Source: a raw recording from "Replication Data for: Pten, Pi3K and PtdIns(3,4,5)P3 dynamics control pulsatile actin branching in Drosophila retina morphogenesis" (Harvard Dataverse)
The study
The authors film living Drosophila retinas (pupal, inferred; exact age not recorded), comparing wild-type eyes with pten3, Pi3K21B and Rac1 Rac2 mutant eyes, Rac1 overexpression and Pi3K-CAAX clones. Reporters cover junctions, F-actin, myosin II, Abi, PIP3, Rac1, Pi3K and Pten. Pi3K makes PIP3; Pten removes it.

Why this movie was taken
It is one of at least two wild-type recordings of the PIP3 sensor with a junction marker, for comparison with the other genotypes; it was not picked for a particular event. Green is tGPH (GFP-tagged PH domain, PIP3 sensor), magenta is Shotgun::Cherry (E-cadherin), overlap is white. The view is face-on; in general each ommatidium shows four cone cells inside two primary pigment cells, surrounded by lattice cells and bristles. There are 64 frames about 60 s apart, 0 to 63.0 min, at 0.133 µm per pixel, with no recorded stimulus. Stacks were z-aligned, Gaussian-smoothed and projected, so depth is lost. The eye is curved and the slab thin: changes in visible area, dark edges or fading can reflect focus drift or bleaching, and sudden whole-field jumps are probably stage, focus or animal movement.

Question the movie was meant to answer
Where is the PIP3 sensor in the wild-type retina relative to E-cadherin junctions, and do its level and the cell contacts change over about an hour?

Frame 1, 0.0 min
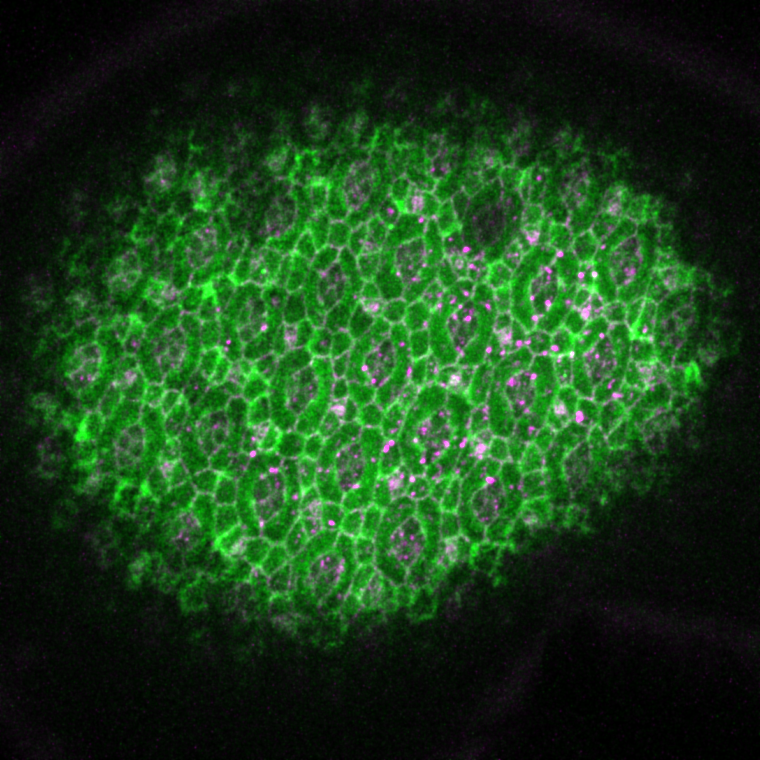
The wild-type pupal retina is an epithelium in which E-cadherin holds each ommatidium together: four cone cells sit within two primary pigment cells, and lattice cells and bristle groups fill the space between units. In other epithelia, actin and myosin pull on such contacts while adhesion resists, so junctions can shorten and lengthen without the sheet breaking. Pi3K makes PIP3 at the membrane and Pten removes it; tGPH binds PIP3, so its balance between cortex and cytoplasm reports that lipid. The experiment asks whether PIP3 sits at the junctions and changes as contacts remodel.

At the start the pattern is already assembled, with paired primary cells forming crescents around the cone cells. Lattice cells look small and polygonal, and in places lie more than one deep between ommatidia, so sorting or pruning may be unfinished. tGPH lines most lattice and primary cell outlines, overlapping E-cadherin, but also fills the cytoplasm, probably as unbound sensor. Some lattice contacts carry much stronger tGPH, suggesting local PIP3 enrichment, though tilted or folded membrane could look the same. Cone cells have less sensor. Round E-cadherin-Cherry puncta away from the outlines are probably endosomes or lysosomes, where Cherry survives acidity; their clustering in some ommatidia may partly reflect depth on the curved eye.

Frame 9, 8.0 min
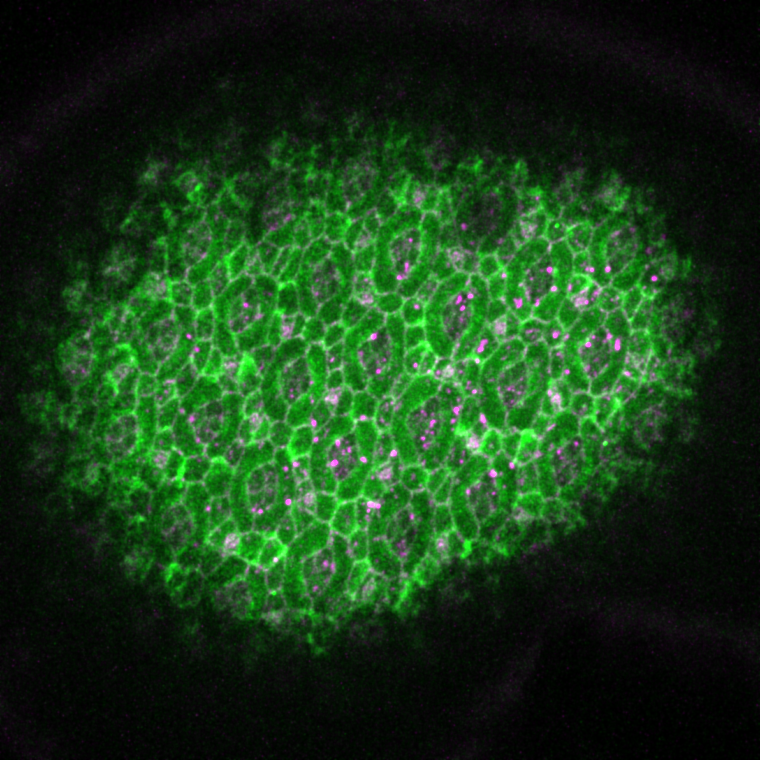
One very small cell closes its apex beside a bristle group next to a central-left ommatidium, while lattice cells elsewhere turn cortical PIP3 over within minutes. Its E-cadherin outline is about 1.5 µm across at the start, shrinks from about 5 min, and by 8 min is barely resolved as neighbours converge. A tGPH patch forms over it by about 1 min and stays bright, so PIP3, or membrane crowded by the closing apex, marks the site. Excess lattice cells die in the pupal retina in other work [PMC1950886], so this may be a pruned cell leaving; sinking of a bristle-group cell would look the same, and no death marker is present.

Other strong tGPH patches fade or appear without such closure: one group between upper ommatidia brightens at about 3 to 4 min and then dims, which fits local, shifting Pi3K and Pten activity rather than fixed folds. The primary cells still enclose their cone cells, and other E-cadherin outlines stay continuous. E-cadherin puncta rearrange between frames, as expected of moving endosomes. Overall sensor level shows no convincing trend.

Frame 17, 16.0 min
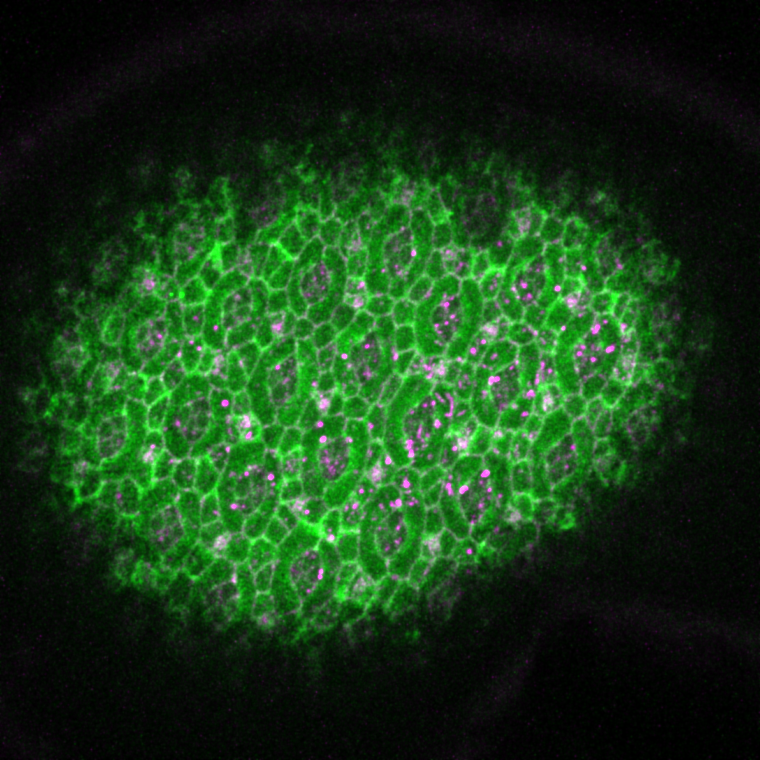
The lattice is losing one apex and exchanging neighbours at another site, while cortical PIP3 keeps shifting between contacts. Beside the central-left ommatidium, the small E-cadherin outline can no longer be seen from about 9 min; tGPH stays over the closed site to about 12 min, then fades as adjoining outlines sharpen across it. The sensor therefore outlasts the visible apex by a few minutes, consistent with PIP3 at a closing site or with leftover crowded membrane.

Between lower-central ommatidia, two lattice cells that lay side by side, meeting near a point, become stacked: from about 12 to 16 min the upper one gains a contact roughly 2 µm long with the adjoining primary cell. tGPH flares at that vertex at 12 to 13 min, as the contact opens, so a local PIP3 burst coincides with contact growth here; one case cannot show cause.

Near a lower bristle group, a lattice cell carries strong sensor around most of its outline at 12 to 13 min and then dims, and a lattice contact between neighbouring lower ommatidia strengthens at about 15 min. The primary cells show no comparable flares within their own territory.

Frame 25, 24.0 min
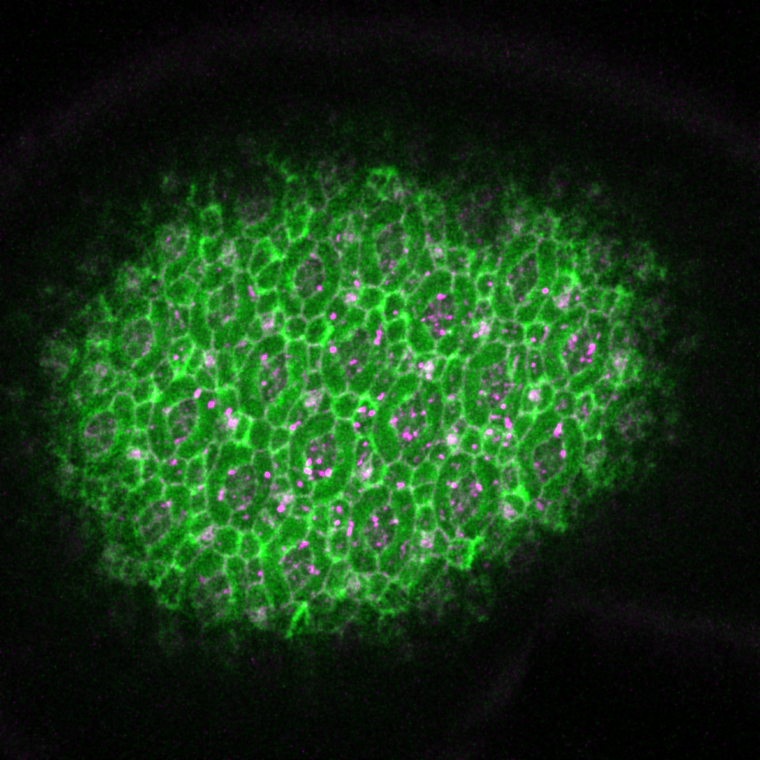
The lattice cells are still building and clearing cortical PIP3 one small neighbourhood at a time, and the strongest new pulse surrounds the pair that has just exchanged neighbours. tGPH brightens around both of these lower-central cells at 20 to 22 min, strongest along the upper cell's new contact with the primary cell, then dims by 23 to 24 min while the stacked arrangement holds. PIP3 could support the new contact, for example through actin assembly, but the contact outlasts the pulse.

The patch between neighbouring lower ommatidia stays strong and changes shape through 22 min, then weakens at 23 min and is largely gone now. Its E-cadherin outlines persist, so sensor loss does not mean the contacts came apart. Other enrichments arise beside the bristle group near the left-hand ommatidium and among lattice cells at the lower right. A bright contact at the lower rim is less certain because membrane tilts there.

The primary cells still show no comparable flares, and I see no further cell loss. E-cadherin puncta keep redistributing, now including a cluster in a lower-central cone-cell group, probably through endosomal movement plus small depth changes.

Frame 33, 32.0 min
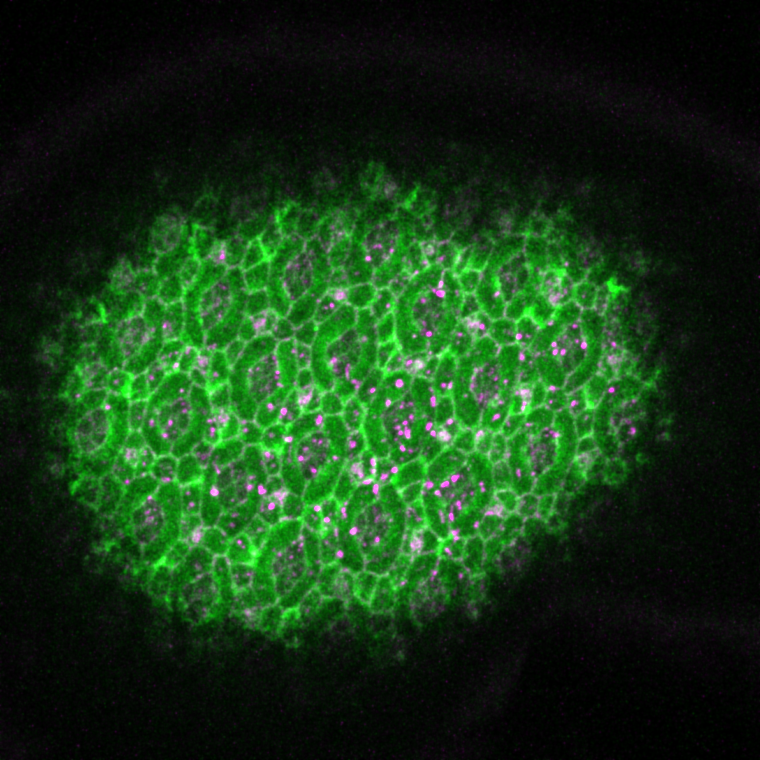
The lattice cells keep passing cortical PIP3 between small neighbourhoods, and one cell near the lower bristle group now fires a second time. This cell, ringed by tGPH at 12 to 13 min, carries a strong crescent on one side from about 24 to 29 min while its E-cadherin outline stays the same, so a single lattice cell can recharge PIP3 after roughly ten quiet minutes without leaving the sheet.

Beside the bristle group near the left-hand ommatidium, a patch peaks at about 25 min, then fades as a compact one appears a short way off at about 27 min, stays strong to about 31 min and shrinks by 32 min. The handover could mean relayed tension or signalling, but two independent pulses would look the same. The lower-right enrichments present at 24 min have cleared, while a lattice contact beside a right-hand ommatidium is now strong. A persistent patch at the upper-right rim is less certain, because membrane tilts there.

The primary cells still show no comparable flares. I see no further neighbour exchange or cell loss in this interval. E-cadherin puncta thin out in an upper-central cone-cell group and gather lower down, probably from endosomal movement plus changing depth.

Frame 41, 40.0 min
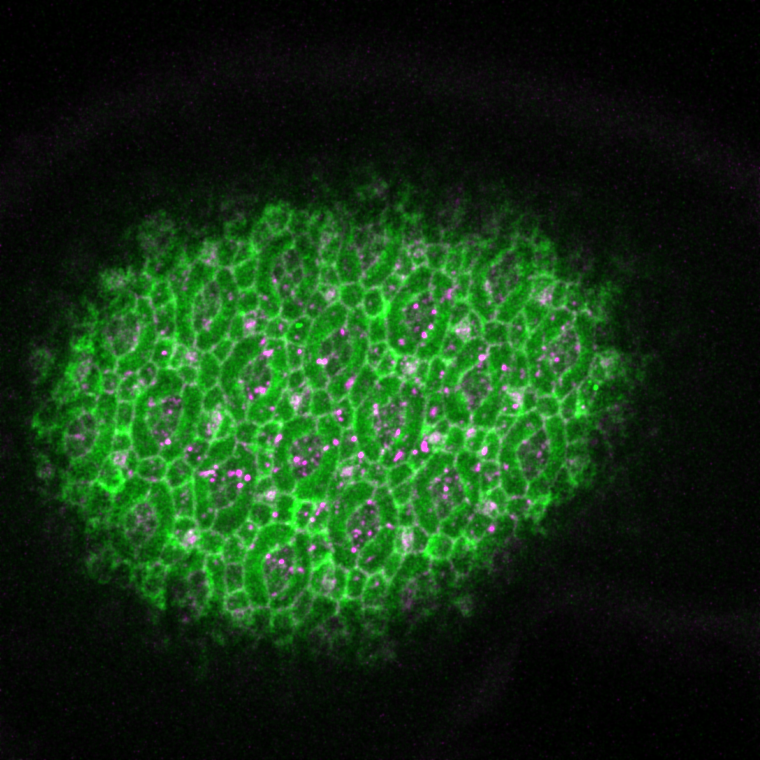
The lattice cells are still clearing and rebuilding cortical PIP3 within minutes, and one contact that pulsed earlier is active again. The tGPH beside the right-hand ommatidium, strong at 32 to 34 min, dims through 36 min and is near background by about 37 min, while E-cadherin outlines there remain. The patch at the upper-right rim also fades by about 36 to 37 min, although slight drift of the curved eye could have removed it from the slab.

Among lower-central ommatidia, tGPH returns from about 36 min around the same lattice cell that flared at 15 to 22 min, so this neighbourhood has cleared and rebuilt its PIP3. From about 38 min a second patch grows on one side of a small rounded lattice cell between two upper-central ommatidia, and by 40 min it forms a thick crescent at the vertex with a primary cell. The sensor spreads beyond the E-cadherin line, so either cell could own it, and membrane near the junction as well as the junction itself must carry the signal. A protrusive patch or crowded membrane could do this.

Well inside their own territory the primary cells still show no comparable flares, and I see no completed neighbour exchange. E-cadherin puncta thin in the central cone-cell group and gather in a lower-left one, probably from endosomal movement plus changing depth.

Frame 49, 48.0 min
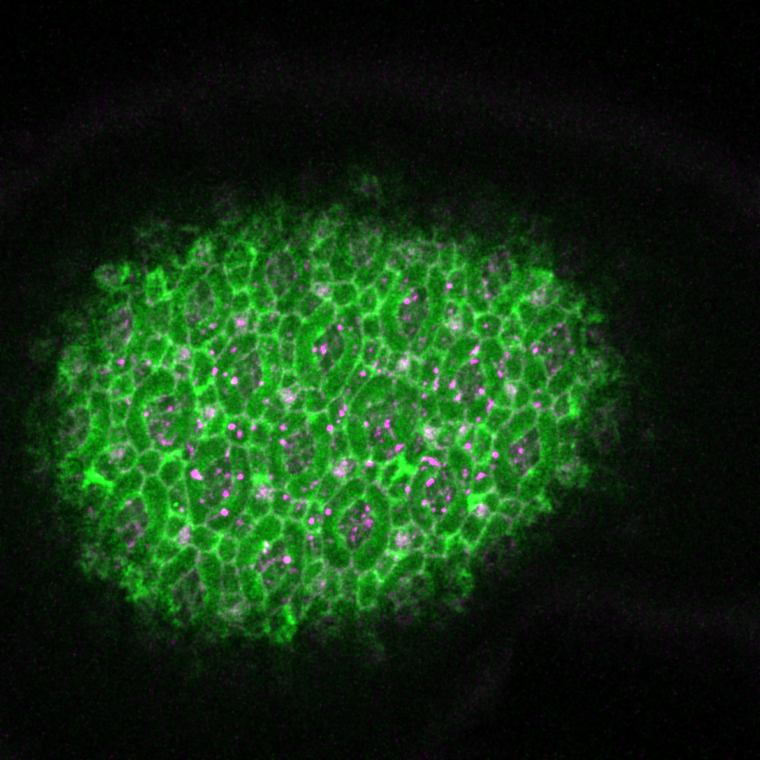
The lower-central pair of lattice cells appears to swap neighbours back, and a PIP3 burst sits on the vertex where it happens. The upper cell's contact with the primary cell tapers to a point by about 40 to 42 min; by 47 to 48 min the lower cell again reaches past it as a wedge, and the two lie side by side as at the start. tGPH gathers at this vertex from about 43 min and is a compact branched patch from 45 min. A burst thus accompanied this exchange in both directions, which fits a role in remodelling contacts but not a simple rule that PIP3 makes one of them grow. In another ordering epithelium, neighbour exchange is driven by random fluctuations in junction length [PMC5703647].

The two enrichments seen at 40 min are brief: tGPH on the other lower-central lattice contact is still strong at 43 min and gone by about 45 min, and the crescent beside the small rounded cell stays strong to 46 min and dims by 47 to 48 min. E-cadherin outlines at both sites persist. A new pulse begins in the lattice beside a left-hand ommatidium at about 47 min. A left-rim patch is less certain because membrane tilts there. The primary cells show no comparable flares within their own territory, and E-cadherin puncta keep regrouping.

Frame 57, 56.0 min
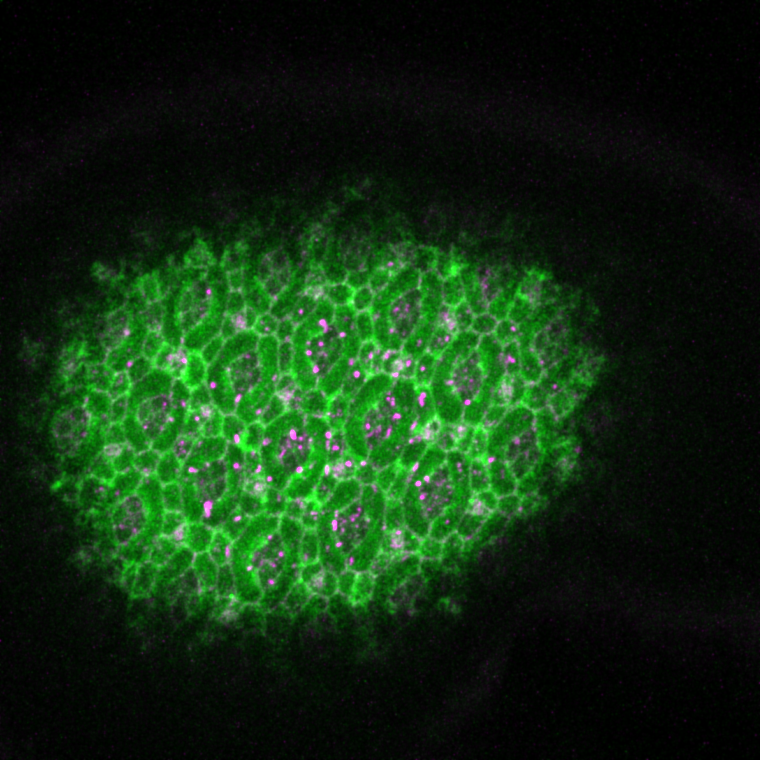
The lattice cells keep pulsing cortical PIP3, and within one cell the enrichment appears to move from contact to contact. Beside the bristle group near a left-hand ommatidium, tGPH lies on a lattice cell's lower contact at 47 to 50 min, dims at about 51 min, and then marks its bristle-facing side from 52 to 56 min. The cell thus shifts where PIP3 builds up, as a wandering Pi3K burst or protrusion would do; contraction of successive contacts is an alternative. The crescent beside the small rounded upper-central cell also returns briefly at 50 min, after dimming at 47 to 48 min.

The branched patch between lower-central ommatidia shrinks from about 51 min and has nearly cleared by 56 min, while the two cells keep their side-by-side arrangement. In the lattice between left-central ommatidia, one contact flares at 51 to 54 min, while a second patch a few micrometres away appears by 50 min and strengthens at 55 to 56 min. The left-rim patch shrinks, although edge tilt or drift could contribute.

The primary cells still lack comparable flares within their territory, and I see no further neighbour exchange. E-cadherin puncta gather in the central cone-cell groups, with one large punctum in a lower-left unit.

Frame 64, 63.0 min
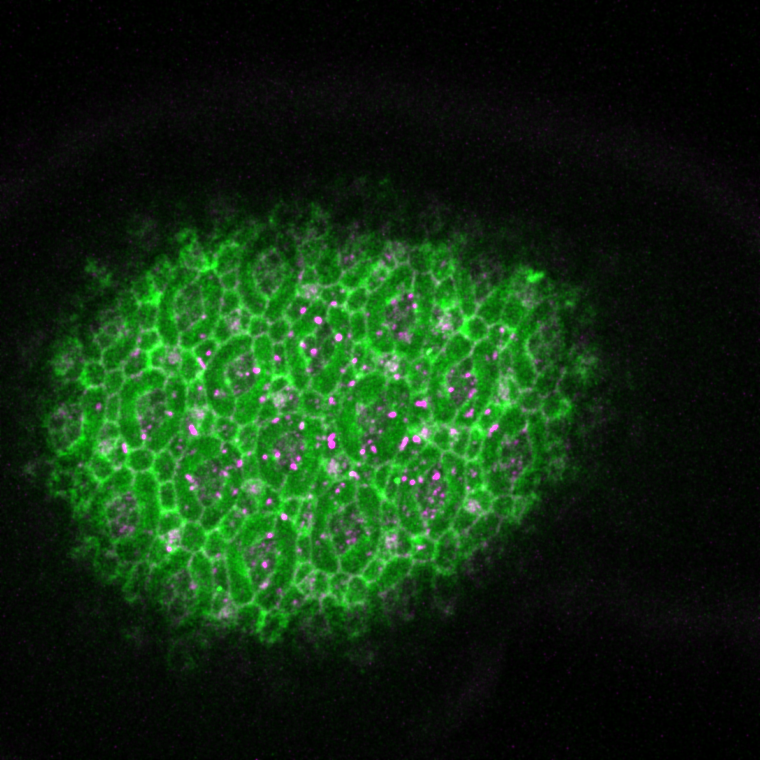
The lattice cells end the hour still cycling cortical PIP3, and the second left-central patch grows into the strongest pulse of this interval. It is continuous from 55 min, spreads along several contacts into a star by 60 to 61 min, weakens at 62 min and is almost gone at 63 min. The star is centred near where four lattice cells meet; E-cadherin there is faint and partly hidden by puncta, and I see no shrunken cell outline at its centre, so this pulse does not look like a closing apex. Sensor filling membrane beside the junctions would fit a local Pi3K burst, perhaps with protrusion: in neurons, local PIP3 is enough to induce lamellipodia [PMC3737352].

The cell beside the left-hand bristle group dims at 57 min and brightens again on its opposite side at 61 to 63 min, while lower-left and right-hand lattice contacts also brighten late; rim patches remain uncertain because membrane tilts there. The primary cells show no comparable flares within their territory, and I see no further neighbour exchange. The large lower-left E-cadherin punctum is lost by 60 min, through endosomal movement or depth.

Over the hour, PIP3 overlaps junctions and pulses locally without a clear overall trend; E-cadherin signal falls by roughly a tenth, which bleaching or depth could explain.

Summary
The pupal retina is held together by E-cadherin junctions, while Pi3K and Pten set the PIP3 level at each cell's membrane. At 0 min the ommatidial pattern is already assembled, and tGPH lines lattice and primary cell outlines above a cytoplasmic pool that is probably unbound sensor. Over the hour, lattice cells raise and clear cortical tGPH in small neighbourhoods, typically for about 6 to 12 min, while the overall level stays flat. The lattice also remodels. A very small apex beside a bristle group closes by about 9 min under a tGPH patch that lasts to 12 min. Two lower-central lattice cells exchange neighbours at about 12 to 16 min and appear to swap back by 47 to 48 min, with tGPH flaring at the vertex each time. Other pulses leave contacts in place: one lower contact is active at 15 to 22 min and again at 36 to 43 min, and a left-central star forms at 55 to 61 min and is almost gone at 63 min. Local Pi3K activity balanced by Pten probably drives the pulses, though membrane crowding could contribute. Primary cells show no comparable flares within their territory.

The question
The movie largely answers this. tGPH overlaps E-cadherin outlines throughout (0 to 63 min) but also fills the cytoplasm, and strong pulses spread beyond the E-cadherin line (40 to 46 min, 55 to 61 min), so PIP3 is not confined to junctions; projection merges junctional with nearby lateral and apical membrane. Its level changes locally in lattice cells without an overall trend. Contacts do change: one apex is lost, and one neighbour exchange occurs and later reverses. Most pulses pass without visible rearrangement, and contact lengths were not followed across the tissue, so whether PIP3 leads or follows length changes remains open. The shrinking visible area probably reflects drift on the curved eye. Comparison with mutants needs the other movies.

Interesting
1. Lattice cells pulse, whereas primary cells do not visibly do so: strong sensor is about eight times more frequent in the lattice and at its borders than within primary and cone cell territory. E-cadherin is no higher at flares than at other outlines, which argues against crowded junctional membrane as the sole cause. I am fairly sure of the difference, but not its cause, and flares on lattice-primary contacts could belong to either cell. A neutral membrane marker and single-cell clones of the sensor would test it.

2. PIP3 bursts accompany a closing apex and a neighbour exchange in both directions. This could mean that PIP3 helps remodel contacts, perhaps through actin, or that remodelling crowds membrane. The rearrangements are fairly clear, but these are single examples. Tracking many contacts with tGPH, F-actin and myosin II would show order, and a caspase reporter would show whether the lost cell was dying.

3. Some lattice sites fire more than once: a cell near a lower bristle group (12 to 13, then 24 to 29 min) and a lower-central contact (15 to 22, then 36 to 43 min). Their outlines can be followed between pulses, so recurrence is likely, but two pulses do not show a regular rhythm. Feedback between Pi3K and Pten or recurring contraction could cause it. Longer, faster movies with segmented cells would show periodicity.

